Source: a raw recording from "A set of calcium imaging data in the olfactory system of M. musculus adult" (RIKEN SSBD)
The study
The authors use in vivo two-photon GCaMP imaging in adult mice to record sensory neuron cell bodies, their axon terminals in olfactory bulb glomeruli, and mitral/tufted cells, comparing activity during nasal airflow (natural breathing, artificial sniffing or continuous flow) and during odors at several dilutions.

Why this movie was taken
It is one of repeated trials at several airflow rates (50, 100, 200, 300, probably mL/min) in the same field, anterior1; this is rate 300, trial 2. GCaMP (variant not recorded) reports calcium in olfactory sensory neuron axon terminals in glomeruli. Both panels show the same 509 x 509 µm field, 1.99 µm per pixel. Left: fluorescence, gray, fixed contrast, lightly smoothed. Right: dF/F against the mean of 0-9 s, blurred: black no change, red +12%, yellow +32%, white +60% or more, blue -10%, cyan -20%. 104 frames, 0.429 s apart, 3-frame running mean, 0.0-44.2 s. Stimulus times are not recorded; airflow onset near 13 s is only inferred, and its end is unknown. No motion or bleaching correction; single sniffs are not resolved, and fast flicker or banding may be aliasing.

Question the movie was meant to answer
Does calcium in these axon terminals change with nasal airflow at this rate, and if so, when and in which glomeruli?

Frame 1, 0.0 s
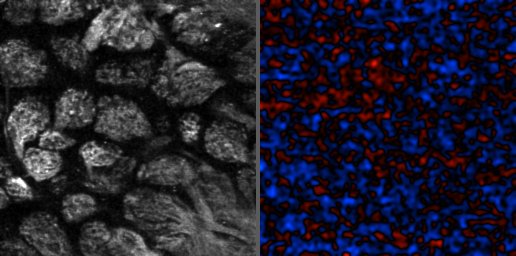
The olfactory sensory neurons end here in glomeruli on the surface of the olfactory bulb. Each neuron in the nose sends one axon to the bulb, and axons sharing an odorant receptor generally converge on the same glomerulus, so each bright, mostly 50-120 µm island pools the terminals of one receptor type. The dark rims between islands probably hold unlabelled periglomerular cells and glia, and the streaked fans in one corner of the field are axon bundles of the olfactory nerve running in to their targets.

When receptors are activated, cAMP opens channels in the cilia, spikes travel down the axon, and calcium enters the terminals and triggers glutamate release onto mitral/tufted cells; GCaMP reports that calcium. Many of these neurons also respond to airflow pressure, through a mechanism thought to share the cAMP pathway, and the experiment asks which glomeruli do so at this flow rate.

For now the terminals appear to be at rest. Relative to baseline, fluorescence varies only in weak, fine mottling that ignores glomerular outlines, as expected from noise; a faint broad rise over a few glomeruli is too diffuse to call a response. Raw brightness differences probably reflect GCaMP expression, axon density and focal depth as well as resting calcium.

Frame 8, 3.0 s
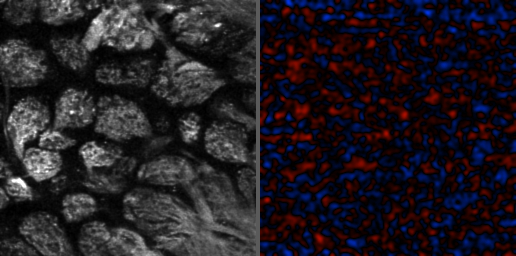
The sensory terminals stay at rest: over these 3 s no glomerulus raises or lowers its calcium as a unit. The broad early rise fades within about a second, which supports leaving it uncounted. Since then the balance has shifted from slightly below to slightly above baseline across much of the field, but only by about the size of the noise. The patches change from frame to frame, cross the dark gaps between glomeruli and often run as horizontal streaks. Axons expressing one receptor would instead brighten together within their shared glomerular outline. Scan-related fluctuation is a likelier cause; the tissue itself moves sideways by less than about 0.1 µm.

This does not mean the neurons are silent. Olfactory sensory neurons are known to fire spontaneously, and natural breathing can drive some of them, but small calcium changes tied to single breaths would be blurred by the frame averaging. What the movie shows is a steady average level, against which a later airflow response can be judged.

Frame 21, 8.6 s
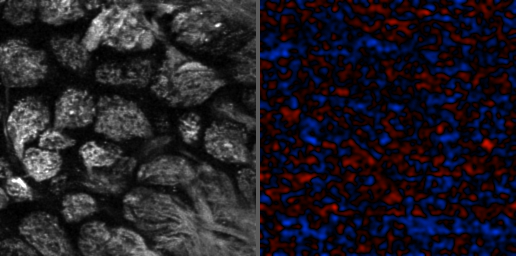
The sensory terminals still hold a steady average calcium level, with no glomerulus rising or falling as a whole. The weak mottling and horizontal bands keep reversing sign within a second or so and cross glomerular borders, so I would still not count them as activity. Because this interval is part of the baseline, such fluctuations should average out to near zero.

One small exception stands out: in a round glomerulus near the lateral edge of the field opposite the large left-hand glomeruli, a spot roughly 15-20 µm wide brightens by about 6.9 s, is strongest near 7.7 s and is still visible at 8.6 s. It also shows in the raw fluorescence and stays in one place, unlike the noise. The rest of that glomerulus does not follow, so this is not a response shared by all its axons. It is possibly spontaneous firing in one axon's terminal branches or a few neighbouring ones, but a slight focal shift bringing a bright terminal into view could look the same.

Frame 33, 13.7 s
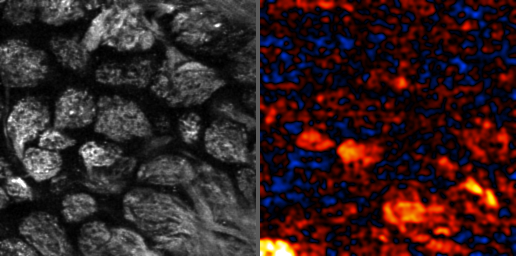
A subset of sensory axon populations has just been switched on. Until 12.9 s no glomerulus changed as a unit, and the brightened spot faded only by about 10.3 s. At 13.3 s terminal calcium starts to rise, close to the inferred airflow onset, first in a dim glomerulus at a corner of the field and faintly in the large streaked glomerulus and the strips within the axon fans. By 13.7 s the corner glomerulus averages about 45%, the strips nearly 30%, and the small oval glomerulus, its bright neighbour and the streaked one each 11-13%. The corner leads by no more than about 0.4 s, which line-by-line scanning of a frame could produce, so it need not have fired earlier.

These increases follow glomerular outlines, unlike the earlier bands, so axons sharing a receptor are probably firing together and loading their terminals with calcium. Bright glomeruli right beside the responders stay flat, which argues against general movement and suggests receptor-dependent sensitivity. Mechanical activation by the flow fits, but trace odour in the air could do the same. The narrow strips may be active axons or terminals partly covered by nerve.

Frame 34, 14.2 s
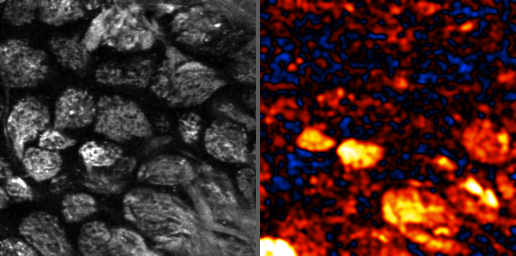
The responding axon populations are still loading calcium together. In half a second the signal roughly doubles, to about 24% in the small oval glomerulus, 34% in its bright neighbour and 23% in the large streaked one, while the strips within the fans reach 50-55% and the corner glomerulus exceeds 70%. The pattern strengthens in place rather than spreading, as expected if each receptor population keeps firing while calcium and GCaMP signal build up. The three-frame averaging stretches even a sudden onset over about a second, so the true rise may be faster.

The round glomerulus at the lateral edge, already raised by about 6% at 13.7 s, now averages 14% across its whole outline, with a hotter spot on its outer side. It has doubled in step with the others, so its axons are probably driven more weakly rather than later. The dim territory beneath the bright neighbour stays near baseline, so it probably belongs to a different receptor population. Most glomeruli in the half of the field away from the responders remain flat, but small foci there are starting to rise, including a cluster of spots in one large glomerulus at almost 20%. The drive is therefore selective without being confined to the fan side.

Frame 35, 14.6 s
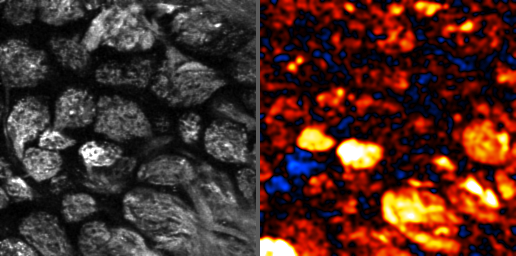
The recruited axon populations keep accumulating terminal calcium in parallel. Since 14.2 s the bright neighbour of the small oval glomerulus climbs from about 34 to 50%, the oval from 24 to 36%, the large streaked glomerulus from 23 to 31% and the round lateral one from 14 to 22% across its whole outline. The round glomerulus gains as fast in proportion as the others, which supports a weaker drive in its axons rather than a delayed one. The corner glomerulus, above 80%, gains least in proportion and is nearing its ceiling.

The glomerulus just below the oval one now dips by about 6%, while a second one beyond it is only about 3% down, hardly outside the noise. Their axons may be losing spontaneous activity, or interneurons driven by the active glomeruli may be inhibiting their terminals; a slight focal shift is also possible, so this needs to persist. Far from the fans, small foci respond too: a bright structure cut off by the opposite field edge reaches about 26% and a cluster of spots in the large glomerulus beside it about 33%, so parts of some distant axon populations share the drive.

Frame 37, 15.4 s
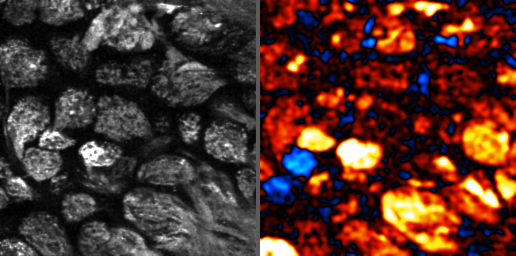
The two dipping axon populations are losing more terminal calcium, while most recruited ones keep or extend their gains. The fall deepens steadily to about 13% in the upper glomerulus and 8% in the lower, and now fills both almost to their outlines, beside the still-bright small oval glomerulus. This strengthens the case for a real, receptor-specific decrease. If these axons were firing spontaneously at rest, a drop in that firing would let calcium and GCaMP signal decay gradually, as seen. Known alternatives are GABA or dopamine from glomerular interneurons acting on the terminals (PMC7304284), or suppression of the neurons in the nose; the movie cannot separate these.

The round lateral glomerulus levels off near 28%, and a partly cut-off glomerulus below it at the field edge reaches 30%. The large streaked glomerulus stays near plateau at about 33%. In two glomeruli far from the fans, patches falling by about 10% now lie beside foci raised by 15-45%. The tissue barely moves sideways and repeat trials at this rate show the same signs in the same places, so these are more likely locally different axon groups than displacement, although a small repeatable focal shift cannot be excluded.

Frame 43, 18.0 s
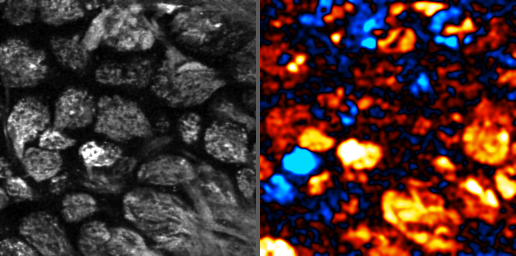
The axon populations are diverging: the excited terminals are passing their peak at different rates, while the suppressed ones keep losing calcium. The upper dipping glomerulus falls from about -19% at 16.3 s to -25% at 18.0 s, beyond the limit of the display, and its lower neighbour follows more slowly, to about -13%. Both fall almost evenly within their outlines, and sideways movement of the tissue stays below about 0.3 µm, far too little to dim whole glomeruli. A sustained loss of spontaneous firing or presynaptic inhibition therefore fits better than movement.

Since 15.4 s the small oval glomerulus slips from about 42 to 30%, and the corner and large streaked glomeruli lose roughly a fifth to a quarter of their rise. The bright neighbour eases less, from 58 to 50%, the round lateral glomerulus holds near 25%, and the partly cut-off one below it is still creeping up to about 34%. If the airflow is still on, the uneven decline probably reflects receptor-neuron adaptation, which calcium is known to drive in the cilia, or growing feedback inhibition at the terminals; weakening drive is also possible. Suppression deepening as the adjacent oval fades suggests it does not simply track that glomerulus's activity. In the two distant glomeruli, patches have sunk to about -20 to -30% beside foci that stay raised, as if only some of their axons were being silenced.

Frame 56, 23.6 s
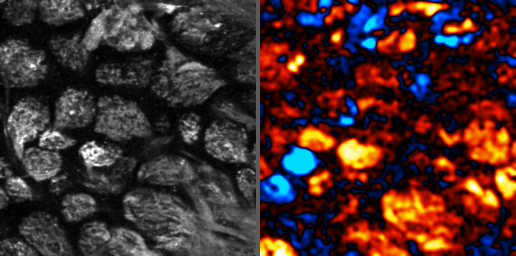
The driven axon populations have settled into a long, slowly declining response, while the suppressed ones stay low. By 23.2 s the bright neighbour of the small oval glomerulus has eased steadily from about 50 to 38%, the fan strips have also lost ground, and the round lateral glomerulus is down from 25 to about 20%. The oval holds near 30% and the large streaked one near 25% after their earlier drop, and the partly cut-off lateral glomerulus stays near 33%. By 23.6 s the corner glomerulus has stepped down from 48 to 36% and the streaked one to 19%, a steeper fall than before.

GCaMP signal normally decays within a few seconds once firing stops, so calcium still raised ten seconds after onset implies drive that lasted almost until now. The gradual loss before the last step fits partial adaptation or presynaptic inhibition. Bleaching alone is unlikely, because many non-responders do not darken.

The upper suppressed glomerulus sits near -25 to -28% throughout, and its lower neighbour sinks to about -17%. Neither rebounds as the excited glomeruli weaken, so suppression is sustained. The lowered patches in the two distant glomeruli persist unchanged, again beside raised foci.

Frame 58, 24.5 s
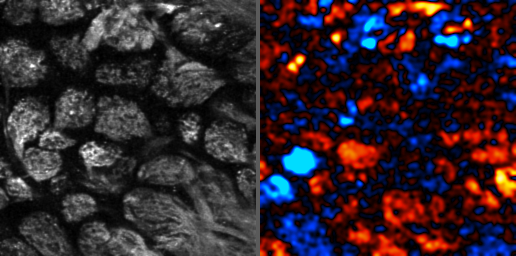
The driven axon populations are losing terminal calcium together, and the sudden fall suggests that the airflow has just stopped. The steep decline begins by about 23.6-24.0 s, a little over 10 s after the rise began. By 24.5 s the bright neighbour has dropped from about 35 to 14%, the small oval glomerulus from 26 to 8%, the large streaked one from 19 to 6% and the corner one from 36 to 11%. Adaptation had eroded these responses slowly and unevenly, so a simultaneous collapse points to loss of a shared drive. Firing probably ceases, and calcium is then pumped out or buffered while GCaMP releases it. The partly cut-off glomerulus at the lateral edge lags, still near 30% in its core.

The two suppressed glomeruli stay near -25 and -18%, so their recovery does not mirror the decay beside them; resumed spontaneous firing or relief from inhibition may take longer. In the two distant glomeruli the raised spots shrink along with the main responders while the lowered patches stay, so a single tissue shift cannot explain both. A faint dip of about 5% over an elongated glomerulus near the corner opposite the fans is too weak and diffuse to call suppression yet.

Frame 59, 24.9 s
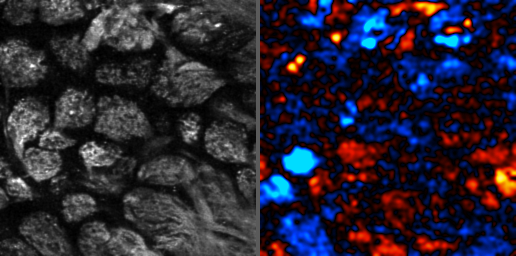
The driven terminals are still clearing calcium, roughly halving their signal every 0.4 s as they near rest, as expected when firing has stopped and the remaining calcium is removed while GCaMP releases its own. The bright neighbour slips from about 14 to 7%, the large streaked glomerulus keeps only about 2%, and the small oval one is indistinguishable from baseline. The partly cut-off glomerulus at the lateral edge still holds about 24% in its core, so its axons may be firing on or clearing calcium more slowly.

The upper suppressed glomerulus eases only from about -25 to -23%, too little to call recovery, and the lower one stays near -18%. The faint dip over the elongated glomerulus now covers more of its outline, at about -7%, deeper than the field around it, which makes a receptor-specific decrease more plausible. Other weak dips, in the half of the field away from the responders, cross glomerular borders and probably remain fluctuation.

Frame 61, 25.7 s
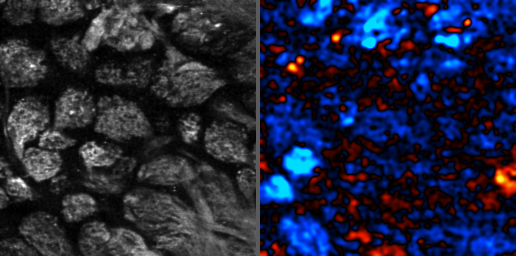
Most of the driven axon populations have now returned close to resting calcium, about 1-2 s after the collapse began. The bright neighbour is within a percent or so of baseline, the large streaked glomerulus leaves only fragments, and the round lateral glomerulus no longer stands out. This slowing decay fits calcium clearance and GCaMP unbinding after the drive ends. The partly cut-off lateral glomerulus still lags at about 16% in its core, although its raised area shrinks, so its axons are probably recovering slowly too.

Suppression outlasts this recovery. The upper suppressed glomerulus has begun to refill, from about -25% at 24.5 s to -20%, while the lower one remains at its lowest, near -19%. If inhibition from the excited glomeruli causes this, it must outlast their activity; slow return of spontaneous firing is equally possible. The elongated glomerulus reaches about -9% across most of its outline, against about -2% for the field, strengthening the case for a weak decrease that appears as the drive ends. Fainter dips spreading over several neighbours cross borders, so fluctuation or slight focal drift is likelier.

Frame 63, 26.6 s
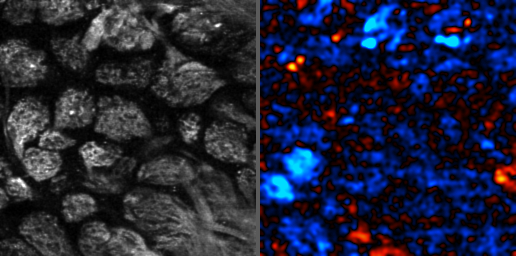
The upper suppressed axon population is slowly recovering, about 2 s after the excited ones collapsed, while the lower one has not yet started. Terminal calcium in the upper glomerulus continues its gradual rise, from about -20 to -17%, and its interior breaks up. Its lower neighbour stays near -17%, with only a small central patch lightening. The lowered patches in the distant glomeruli hardly change, so a general slide of the tissue is an unlikely cause. Spontaneous firing may be returning, slowly refilling the terminals with calcium, or a slow presynaptic inhibition may be wearing off.

The elongated glomerulus's weak dip also eases, to about -5%, as a brief receptor-specific decrease would, though fluctuation remains possible. Most main responders now sit at or slightly below baseline, but this weak deficit crosses their borders, so I would not call it an undershoot. The partly cut-off lateral glomerulus stays raised, so slow clearance or continued firing remains open.

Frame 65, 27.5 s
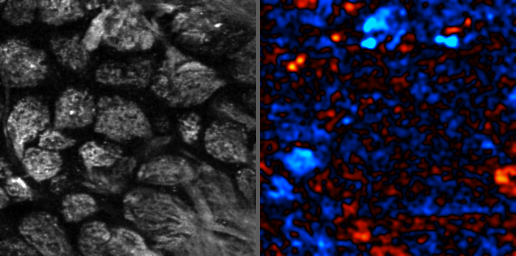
The recovery of the suppressed axon populations now holds up, and the lower one has overtaken the upper. Terminal calcium in the lower glomerulus climbs from about -17 to -9% within a second, starting around its small central patch. The upper one eases from about -17 to -13% and keeps a lower spot along one edge. The lowered patches in the distant glomeruli stay near -25 to -30%, so tissue sliding back cannot easily explain this.

The lower population was slower to fall and later to start recovering, but it is quicker to refill, so recovery is probably set separately for each receptor population or glomerulus, not by one bulb-wide signal. Returning spontaneous firing at different rates would do this, as would local presynaptic inhibition wearing off unevenly.

The main responders show only weak mixed bands around baseline, which supports not calling their earlier deficit an undershoot. The partly cut-off lateral glomerulus remains raised with little decline, which makes slow calcium clearance alone less convincing; continued firing or a lasting local change in focus is likelier.

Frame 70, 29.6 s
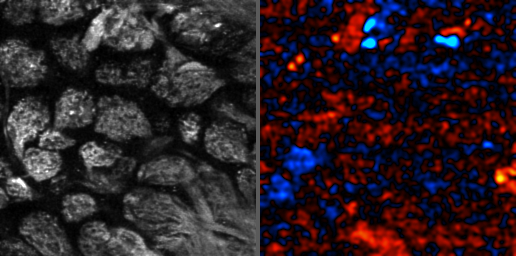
The two suppressed axon populations continue to refill with calcium, about 5 s after the driven ones collapsed. The upper glomerulus eases from about -13 to -7%, and its lower neighbour reaches a similar level. Both decline in place, so the upper one has largely made up its lag. A gradual return of spontaneous firing, or slowly fading inhibition, fits.

The bright elongated lobe of the large glomerulus at the field edge away from the fans now rises above baseline. It had been lowered by about 5-9% through most of the driven period, returns to baseline near 27 s and reaches about 10% by 29.6 s, while the field as a whole stays near baseline. A mildly suppressed axon group rebounding with extra spontaneous firing would do this, although slight focal drift could contribute. The glomerulus tip beside the large streaked one also brightens to roughly 10-15%, possibly as a brief bout of firing. Horizontal bands across mid-field cross glomerular gaps, so I would not count them. The partly cut-off lateral glomerulus stays raised.

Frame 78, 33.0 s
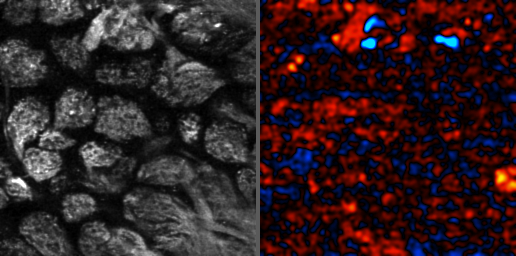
The two suppressed axon populations are nearly back to resting calcium, about 8 s after the driven ones collapsed, again at different rates. The lower glomerulus, level with its neighbour at 29.6 s, shrinks to a patch by 30.9 s and from 31.8 s is hard to tell from the mottling. The upper one keeps a compact dip within its outline, easing from about -7 to -3% on average while the surrounding field sits slightly above baseline. This supports recovery set locally, by returning spontaneous firing or by fading presynaptic inhibition.

The rise in the glomerulus tip beside the large streaked one breaks up within about 2 s, so it may have been a brief spontaneous bout, though fluctuation is possible. The elongated lobe instead stays near 10%, so its rebound lasts for seconds and outlives any brief burst. The lowered patches in the two distant glomeruli also persist at -20 to -27%, the slowest recovery in the field. The partly cut-off lateral glomerulus does not decline and its raised area even broadens, which makes slow calcium clearance unlikely; ongoing firing or a lasting local focal change remains.

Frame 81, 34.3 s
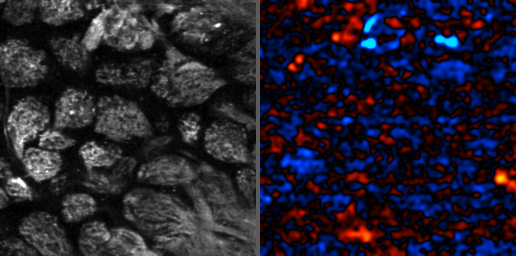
The sensory terminals remain near rest, with no new glomerulus-wide response. Much of the field, including the dark gaps between glomeruli, drifts from slightly above to slightly below baseline. A shared loss of axonal calcium would spare those gaps, so fluctuation or slight focal change is likelier.

Against this drift, the upper suppressed glomerulus keeps its dip near -7%, so its recovery appears to stall, though the field-wide fall may be hiding some. A similar weak dip appears in the upper, bright crescent of a large triangular glomerulus, growing from 33.9 to 34.3 s; it covers only part of the outline and needs to persist. Meanwhile a patch at the glomerular border beside the large streaked glomerulus peaks at 15-20%. It is not a new bout: the patch has stayed raised, mostly at 9-15%, since the driven period, so a few axons there may still be firing or some focal change lingers.

The elongated lobe's rebound fragments to about 5%, about as much as the field falls plus a little more. The partly cut-off lateral glomerulus also shrinks to a smaller core, leaving slow decay of its activity possible again.

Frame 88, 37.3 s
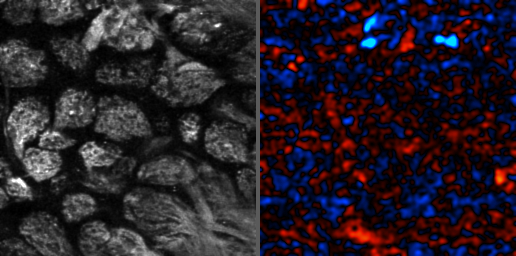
The last fully suppressed axon population is nearing resting calcium, about 12 s after the driven ones collapsed. The upper suppressed glomerulus holds its dip through 35.6 s, at about -7 to -8%, then weakens and by 37.3 s averages about -3%, in faint patches. Returning spontaneous firing or the last of a presynaptic inhibition wearing off fits, although the whole field, gaps included, drifts upward at the same time and probably exaggerates the recovery.

The dip in the triangular glomerulus also dissolves by about 36.5 s, so it was more likely fluctuation or focal drift than suppression. The raised patch beside the large streaked glomerulus lengthens into a strip along the glomerular border by 36.0 s, then shrinks by 37.3 s without disappearing, so it still looks like a lingering rise in a few axons with noise on top. The partly cut-off lateral glomerulus dims further while the lowered patches in the two distant glomeruli persist near -20 to -25%. Slowly fading activity there is possible, though the changes are small and a local focal change remains open.

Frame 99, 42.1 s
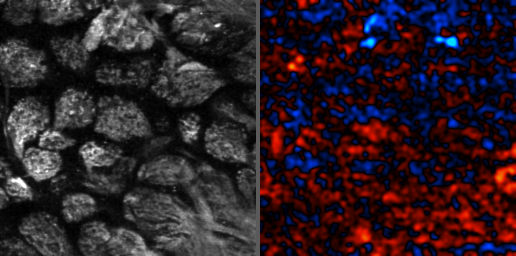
The sensory terminals remain near rest, and no receptor population shows a new response across its whole glomerulus. By 42.1 s the fan-side half of the field, gaps included, has drifted slightly above baseline while the opposite half sits slightly below. Firing in individual axon populations would respect glomerular outlines, so this is probably fluctuation or slight focal drift.

The upper suppressed glomerulus has almost recovered: on average it moves only between about 0 and -3%, so the weak, patchy dip that keeps returning there is close to the noise, and passing horizontal bands blur it. Spontaneous firing may still be marginally below its earlier level. The lowered patches in the two distant glomeruli are also lifting at last, to about -15 to -18%.

The partly cut-off lateral glomerulus brightens near 38-39 s, weakens at 40.3 s and is raised again at 42.1 s, some 18 s after the driven axons collapsed. It has moved up and down by a few percent without a clear trend since about 37 s, which does not fit steady clearance of calcium; intermittent firing is possible, but a lasting local change in focus at this bright edge is at least as likely.

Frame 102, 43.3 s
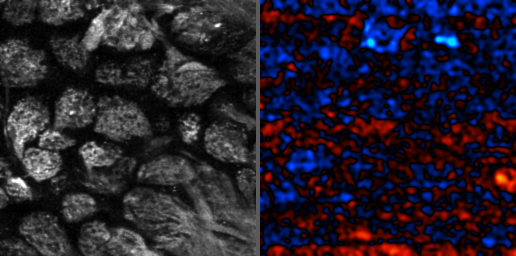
The sensory terminals remain at rest, but the upper suppressed glomerulus still falls slightly short of its earlier level, about 19 s after the driven axons collapsed. Its dip averages about -5%, stays in place through the interval and gathers into a patch filling much of its outline by 43.3 s. That could mean incomplete recovery, with spontaneous firing still reduced or some inhibition lingering, but slow focal drift could also contribute. Its lower neighbour shows a comparably small deficit of about 3-4%, after sitting slightly above baseline, so fluctuation is hard to exclude.

Half the field, gaps included, slips further below baseline, so the weak dip spreading around the lowered patches of the large bright glomerulus is probably drift, not new suppression. In a large glomerulus at the opposite side from the round lateral one, a pair of small spots fades from about 20-25% to near 10%. These spots first brightened at the start of the driven period and have stayed raised since, so this is the late end of a long-lasting rise in a few axons, or of a lasting focal change, not a brief bout. The partly cut-off lateral glomerulus contracts to a compact core near 25-30%, leaving intermittent firing or local focal change unresolved.

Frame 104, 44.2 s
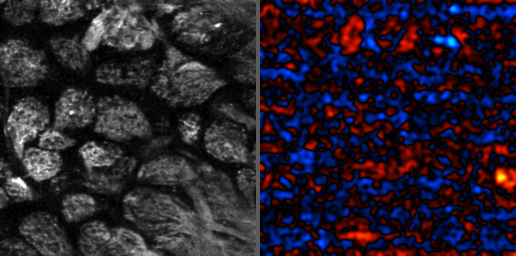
The sensory terminals end the movie near rest, about 20 s after the driven axons collapsed. The upper suppressed glomerulus loses much of its patch within a second and averages about -5%. The weak deficit across the half of the field away from the axon fans, gaps included, breaks up at the same time, so the gathering at 43.3 s was probably partly drift. In the large bright glomerulus the broad dip also lifts and its lowered patch has recovered to about -9%, while the one in the glomerulus beside it remains near -14%: these small axon groups, or a slowly relaxing focal change, return last. The partly cut-off lateral glomerulus still reaches about 30% or more in its core, with firing or focal change unresolved.

Overall, several receptor populations gained calcium for about 10 s, probably while air flowed; two whole glomeruli lost it and recovered more slowly, parts of a few others rose or fell with them, and many stayed flat. That selectivity fits receptor-dependent airflow sensitivity, but without stimulus times the movie cannot exclude trace odour.

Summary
Olfactory sensory neurons sharing a receptor converge on one glomerulus, so calcium there reports that population's terminal activity and readiness to release glutamate. Until 12.9 s the terminals stayed steady. From 13.3 s several populations gained calcium nearly in parallel: a dim corner glomerulus, the small oval one, its bright neighbour, the large streaked one, strips within the axon fans, the round lateral glomerulus more weakly, and small foci farther away. Two glomeruli beside the small oval one instead lost calcium from about 14.6 s, reaching about -25 to -28% in the upper and -17 to -19% in the lower. Excitation declined slowly, then the driven terminals fell together from about 24 s and neared rest by 25.7 s, probably because a shared drive ended after about 10 s. The upper suppressed glomerulus began refilling at about 25 s; the lower waited until about 27 s, then refilled faster, reaching baseline near 32-33 s. The upper kept a faint, uncertain deficit to the end.

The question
Largely answered for this field. Terminal calcium clearly changes in selected glomeruli: the 14.6 s frame shows rises filling some outlines while many neighbours stay near baseline, and the 24.9 s frame shows these rises largely gone while two glomeruli remain suppressed. The rise starts near 13.3 s and the collapse near 24 s, blurred by frame averaging and line-by-line scanning. Two other trials at this rate show the same glomeruli rising and falling with similar sizes. In single trials at 50, 100 and 200, the same main responders gave smaller rises that mostly faded within about 5 s, so strength and duration seem to grow with flow; one trial per lower rate cannot prove it. Attributing this to airflow remains an inference, because stimulus times are unrecorded and trace odour could act similarly. Receptor-dependent sensitivity to airflow through the cAMP pathway is reported (PMC12506969).

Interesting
1. Two populations lost about 20-25% of their signal, in all three trials at this rate to differing depths. They probably fire tonically at rest, and flow either silences them in the nose or evokes presynaptic inhibition. I am confident of the decrease, not of its cause. Recording the same receptor's cell bodies, or blocking GABA-B and D2 receptors on the bulb, would separate these.

2. Suppression outlasted excitation, and the two glomeruli recovered on different schedules. Small patches in two distant glomeruli stayed low even longer, at the same places in repeat trials. Sideways tissue movement was far too small to explain them, but a repeatable focal shift is not excluded. This suggests local or receptor-specific control, with moderate confidence; axial motion tracking and varied flow durations would test it.

3. Driven glomeruli lost roughly a third to almost half of their peak before collapsing together. The small oval and corner glomeruli faded early, the bright neighbour and the round one more gradually, and the partly cut-off lateral one hardly at all before lingering afterwards. Adaptation may differ between receptor populations, though waning flow could contribute; confidence is low to moderate. Longer flow steps with recorded pressure, charcoal-filtered air and paired cell-body imaging could distinguish these.

